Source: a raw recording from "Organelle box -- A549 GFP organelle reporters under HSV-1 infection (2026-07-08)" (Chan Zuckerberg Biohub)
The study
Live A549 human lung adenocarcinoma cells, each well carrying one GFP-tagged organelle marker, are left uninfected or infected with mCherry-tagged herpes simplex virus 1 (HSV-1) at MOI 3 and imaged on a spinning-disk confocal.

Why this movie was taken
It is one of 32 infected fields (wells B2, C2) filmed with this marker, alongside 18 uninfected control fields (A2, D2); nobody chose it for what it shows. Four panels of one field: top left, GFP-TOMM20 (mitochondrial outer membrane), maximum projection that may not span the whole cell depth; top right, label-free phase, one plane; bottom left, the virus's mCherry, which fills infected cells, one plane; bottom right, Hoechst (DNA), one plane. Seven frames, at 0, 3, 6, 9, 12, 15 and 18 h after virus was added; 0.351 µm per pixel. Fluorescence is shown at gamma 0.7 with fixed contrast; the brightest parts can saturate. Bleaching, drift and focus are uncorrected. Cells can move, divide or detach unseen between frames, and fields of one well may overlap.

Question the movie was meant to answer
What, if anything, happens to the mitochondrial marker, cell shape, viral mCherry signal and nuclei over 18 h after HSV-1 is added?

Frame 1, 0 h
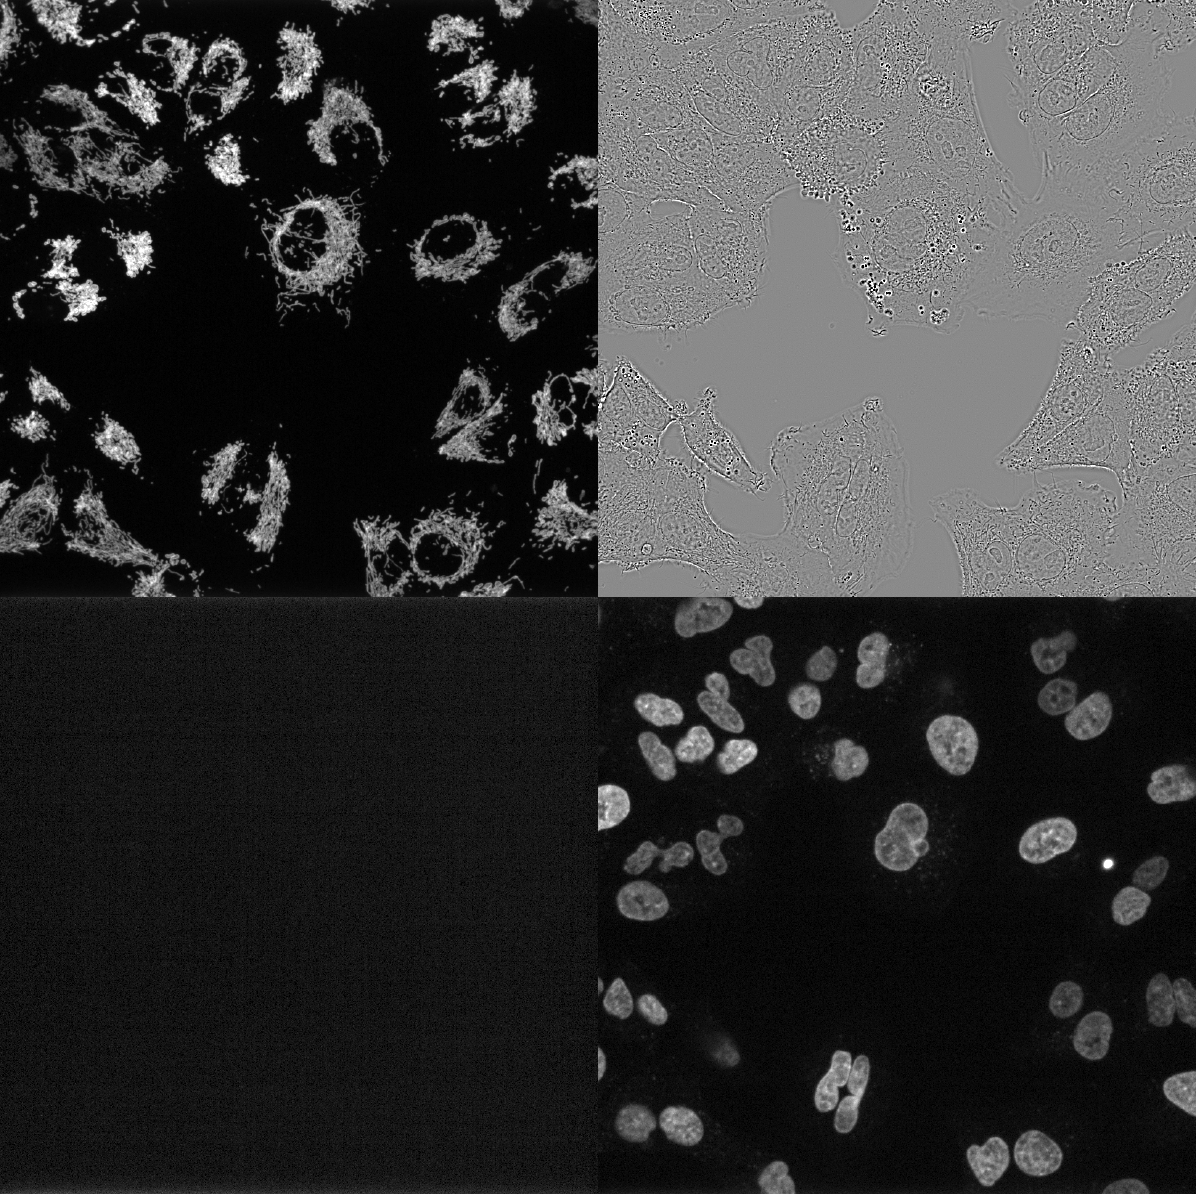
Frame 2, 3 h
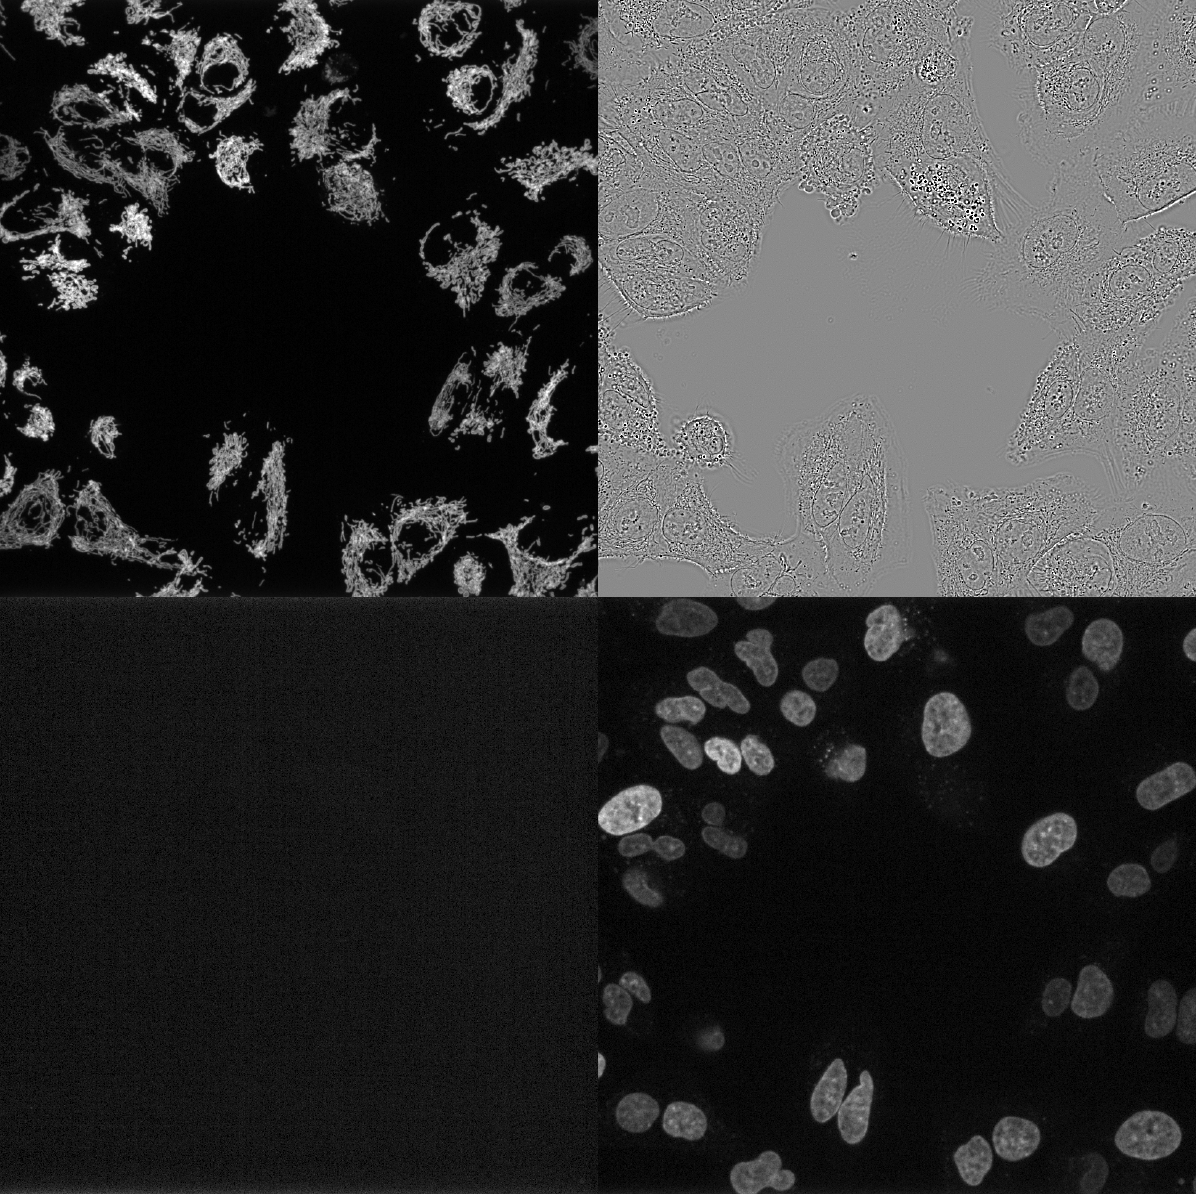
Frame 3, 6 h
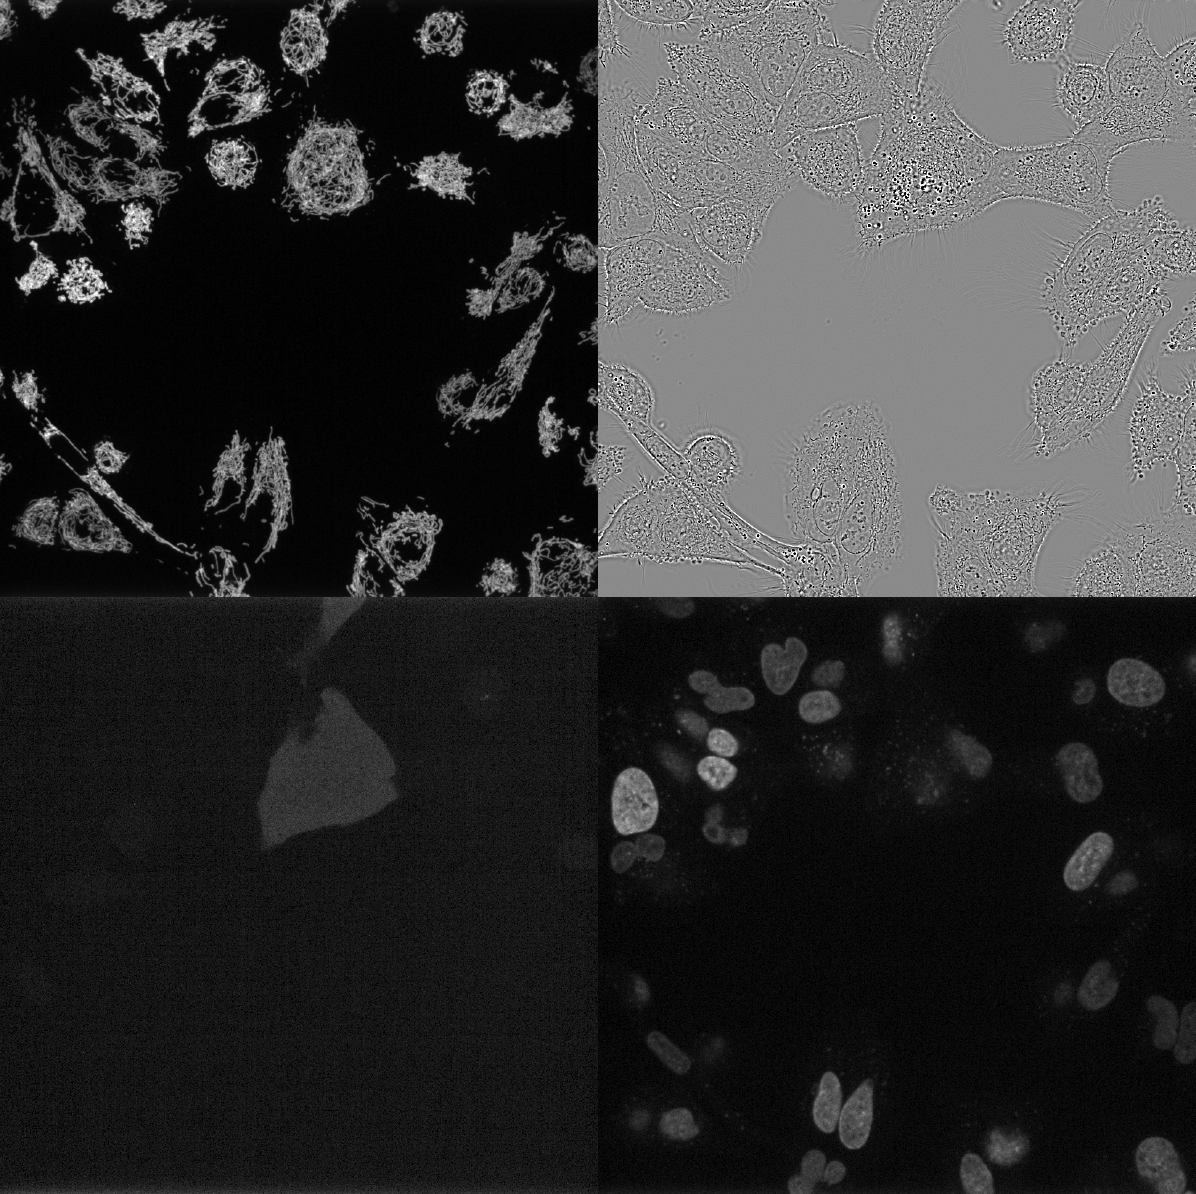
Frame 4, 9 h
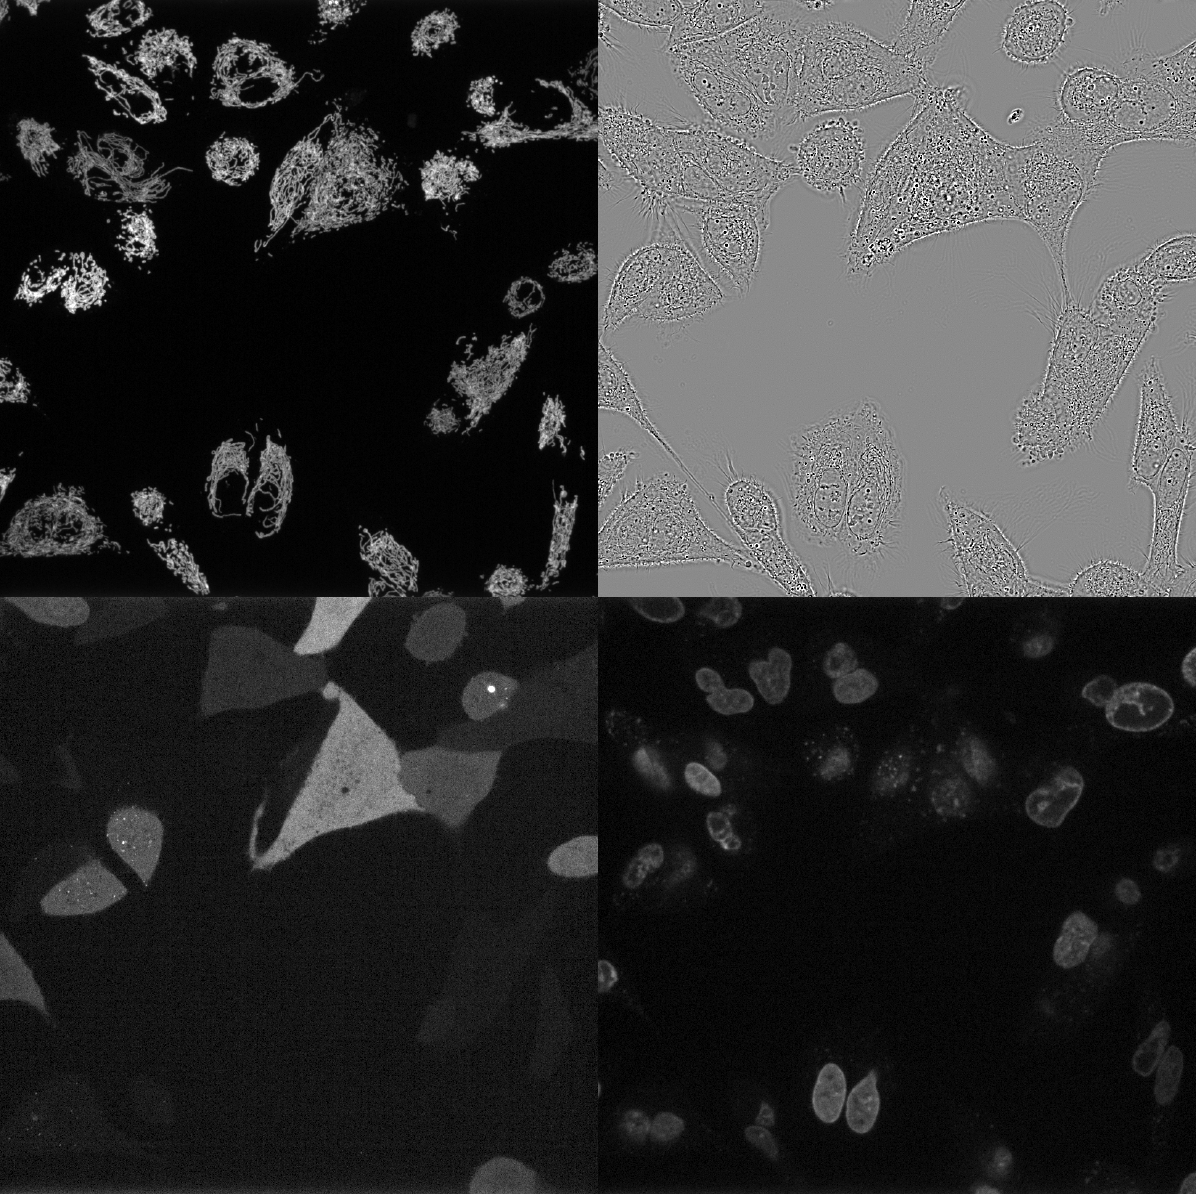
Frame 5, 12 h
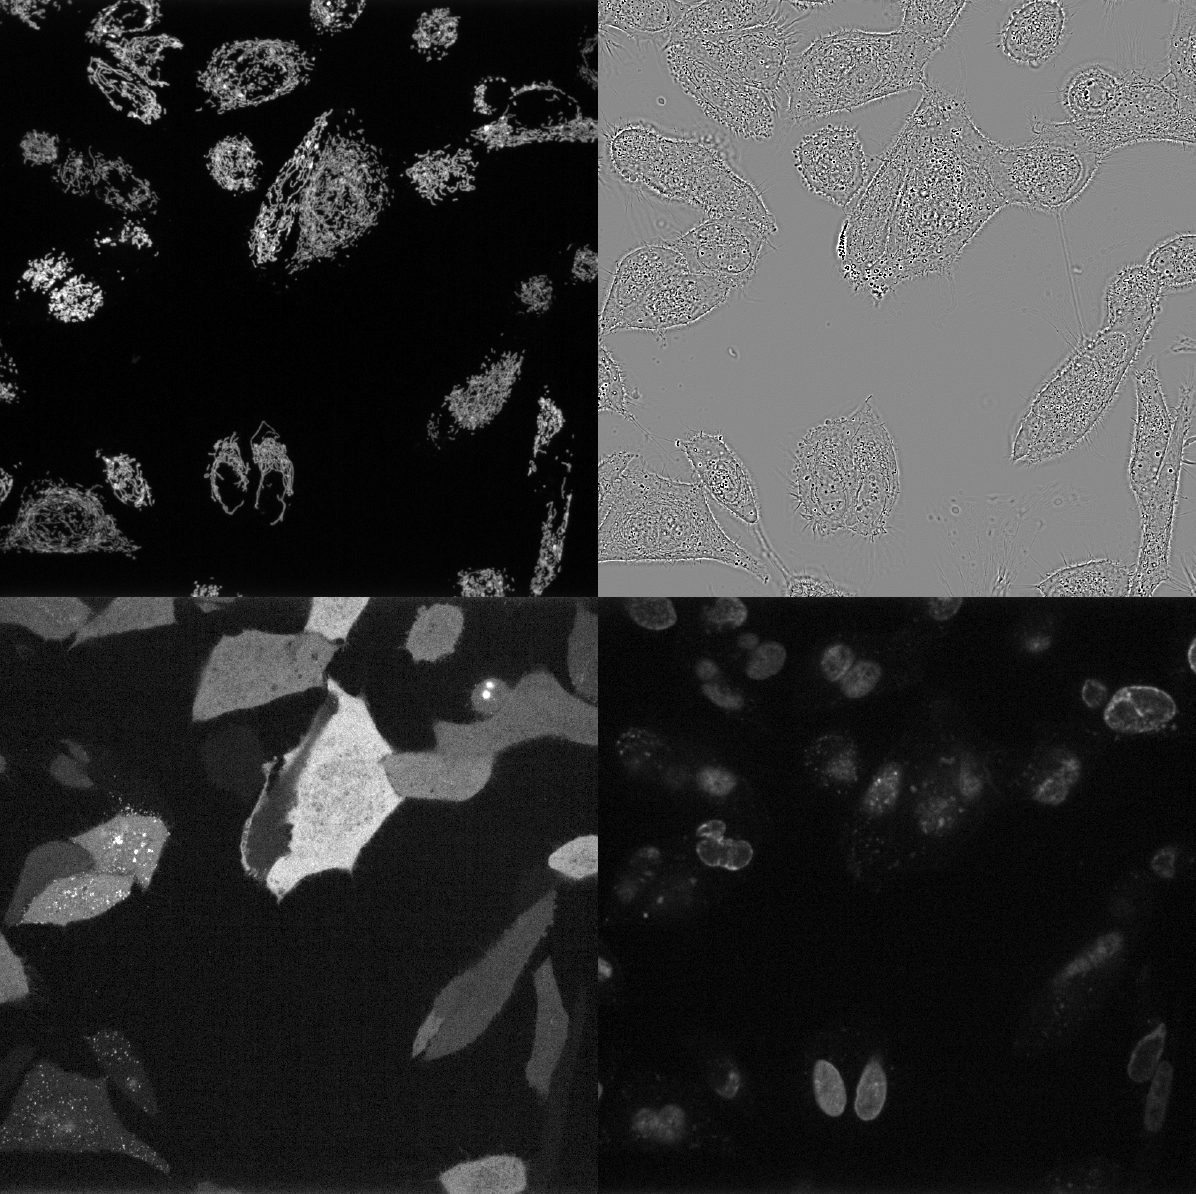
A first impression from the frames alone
A pair stays mCherry-negative for 18 h yet remodels its mitochondria strongly. Seen: both cells stay at mCherry background with evenly filled nuclei while nearly every other cell turns positive. Their short rods become long, looping tubules by 9-12 h, then shrink to small clumps at 15-18 h as the cells retract. Inference: they may be uninfected bystanders responding to secreted signals, silently or abortively infected, or stressed. Remodelling without reporter expression means mCherry cannot be used as the boundary of the response.

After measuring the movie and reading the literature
Mitochondria shift before the viral reporter appears
Two neighbouring cells that barely show the virus's red reporter lengthen and then shorten their mitochondria, but the average cell in all four infected fields shifts the same way, also while still dark, so the pair is most likely a slow or weak infection rather than a proven bystander reaction.

Not tested: whether the pair carries virus, what drives the change, and whether dark cells at 9 h are the same cells that are red at 18 h (no stains, no tracking).

What is seen: in one pair of adjoining cells, mitochondria go from short rods to long looping tubules at 9-12 h and to a small compact mass by 18 h as the cells retract. Free ends per 100 µm fall from 23.7 to 10.8 at 9 h and return to 24.4. The pair is dark in mCherry to 12 h, with a very faint excess at 15-18 h (+0.92 grey at 18 h; null -0.21 +/- 0.29), possibly a late onset or stray signal. The pair may be one binucleate unit.

The dataset gives the context. Median ends fall from 0 to 6 h in 4 of 4 infected fields and rise in 2 of 2 controls. Dark cells take part: 17.4 at 6 h (103 of 119 cells) and 16.9 at 9 h (63 of 115), against 27.1 and 25.6 in controls. By 18 h 107 of 112 measured nuclei are positive, so most dark cells were probably infected and late in reporting. The pair lies in the lowest 3% at 9 h.

Limits count against a stronger claim. This is a shift of the population: only about a quarter of infected-well cells at 9 h fall below the control 5th percentile. At 18 h infected wells equal controls, so the late phase is a return to baseline. Dark cells lag red ones only in pooled 12 h data; no field alone shows it, and the 4 darkest non-pair cells at 15 h are not long. Infected wells began slightly lower at 0 h. In the densest 6 h bin the difference nearly vanishes. The maximum projection can join overlapping tubules and exaggerate the field shift, but not the loops resolved in the pair.

So mCherry does not mark the start of the mitochondrial change in these four fields: supported, with the reporter's lag the simplest reason. An uninfected bystander is not supported and not excluded. Late or weak infection is likeliest (55%), then abortive infection (20%), bystander (15%).

Elongation followed by fragmentation is published for HSV-1 (PMC11045090; also PMC7948757; PMC9262197), as are reporter-dark abortive cells (PMC6570482) and variable onset (PMC5671993). What remains new is one live pair followed dark through the course, and the pre-reporter timing in A549; the search was limited. The decisive check is staining such cells for viral genomes, early transcripts and interferon genes, with inactivated-virus and conditioned-medium controls.

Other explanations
1. Silent or abortive infection (about 20%). For: no clear reporter, no obvious replication compartment; HSV-1-exposed ICP4-negative cells mostly carry some viral transcripts (PMC6570482). Against: faint late mCherry. Untested.
2. Uninfected bystander answering a secreted signal (about 15%). For: ideal Poisson at MOI 3 leaves about 5% uninfected (inference); the pair is 2 of 22 measured nuclei; the few darkest 15 h cells do not rule it out. Against: infected wells are already lower at 3 h (19.7 vs 23.7, p 4e-4), early for a secreted response, though part of that gap exists at 0 h. Not excluded.
3. Well-level effect of inoculum, medium, density or handling (about 8%). For: 2 wells per condition, 2 of 6 offered control movies opened, no mock-inoculum or inactivated-virus control in the record; controls fill in, infected wells do not. Against: both infected wells agree; the 9 h difference holds in all three crowding bins (19.6/17.2/16.2 vs 31.0/26.0/23.1); at 6 h it nearly vanishes in the densest bin (16.3 vs 18.0).
4. Projection or resolution artefact (about 2% for the pair; larger for the size of the field shift). For: a maximum projection of possibly partial depth can join overlapping tubules in retracting cells and hide free ends, at 0.351 µm per pixel. Against: the pair's separate loops are resolved by eye at 9-12 h; its ends rise again while it keeps shrinking.

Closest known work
Nearest: PMC11045090 (opened passages): HSV-1 lengthens mitochondria, 2.0 µm uninfected to 2.8 at 8 h and 2.9 at 12 h; cites fragmentation after 18 h. Same order; differs: fixed MEF/Vero cells, no reporter-dark live cells. What is left as new: one live pair followed dark through the course, and a field-level shift before this reporter is visible in A549.
PMC7948757 (opened passages): timestamp HSV-1, TOM20, MOI 3, staged fibroblasts; elongated networks at late stage; cells without viral protein counted as noninfected.
PMC9262197 (opened passages): longer mitochondria already in early-stage infected U2OS, branching late; no reporter-dark class in passages read.
PMC8609356 (opened passages): fragmentation at 18 h in THP-1; cites UL12.5 hyperfusion in mouse cells.
PMC6570482 (opened passages): reporter-negative exposed cells mostly abortive, a rare subset antiviral; no mitochondrial shape.
PMC5671993 (opened passages): HSV-1 mCherry onset differs by more than 3 h between cells at MOI 5; no mitochondria.
PMC4621119 (abstract only): infected cells activate DNA synthesis in uninfected neighbours; bystander precedent.
PMC13585023 (opened passages): HSV-1 alters mitochondrial homeostasis; no reporter-dark cells in passages read.

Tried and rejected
Rim/core Hoechst as an infection marker: does not separate positive from negative in the main field. Branch density: no clean separation. Automatic phase footprint merged the field at 18 h; replaced by hand outlines with a shifted-outline null. Background box in a check was invaded by a bright cell from 12 h; discarded. TOMM20 fall: bleaching not controlled. Tracking of 9-h-dark cells to 18 h: not done and no calls left. Four of six listed control movies not opened (limit of five). An earlier wording, 'almost every cell does the same', was dropped because single-cell ranges overlap controls.

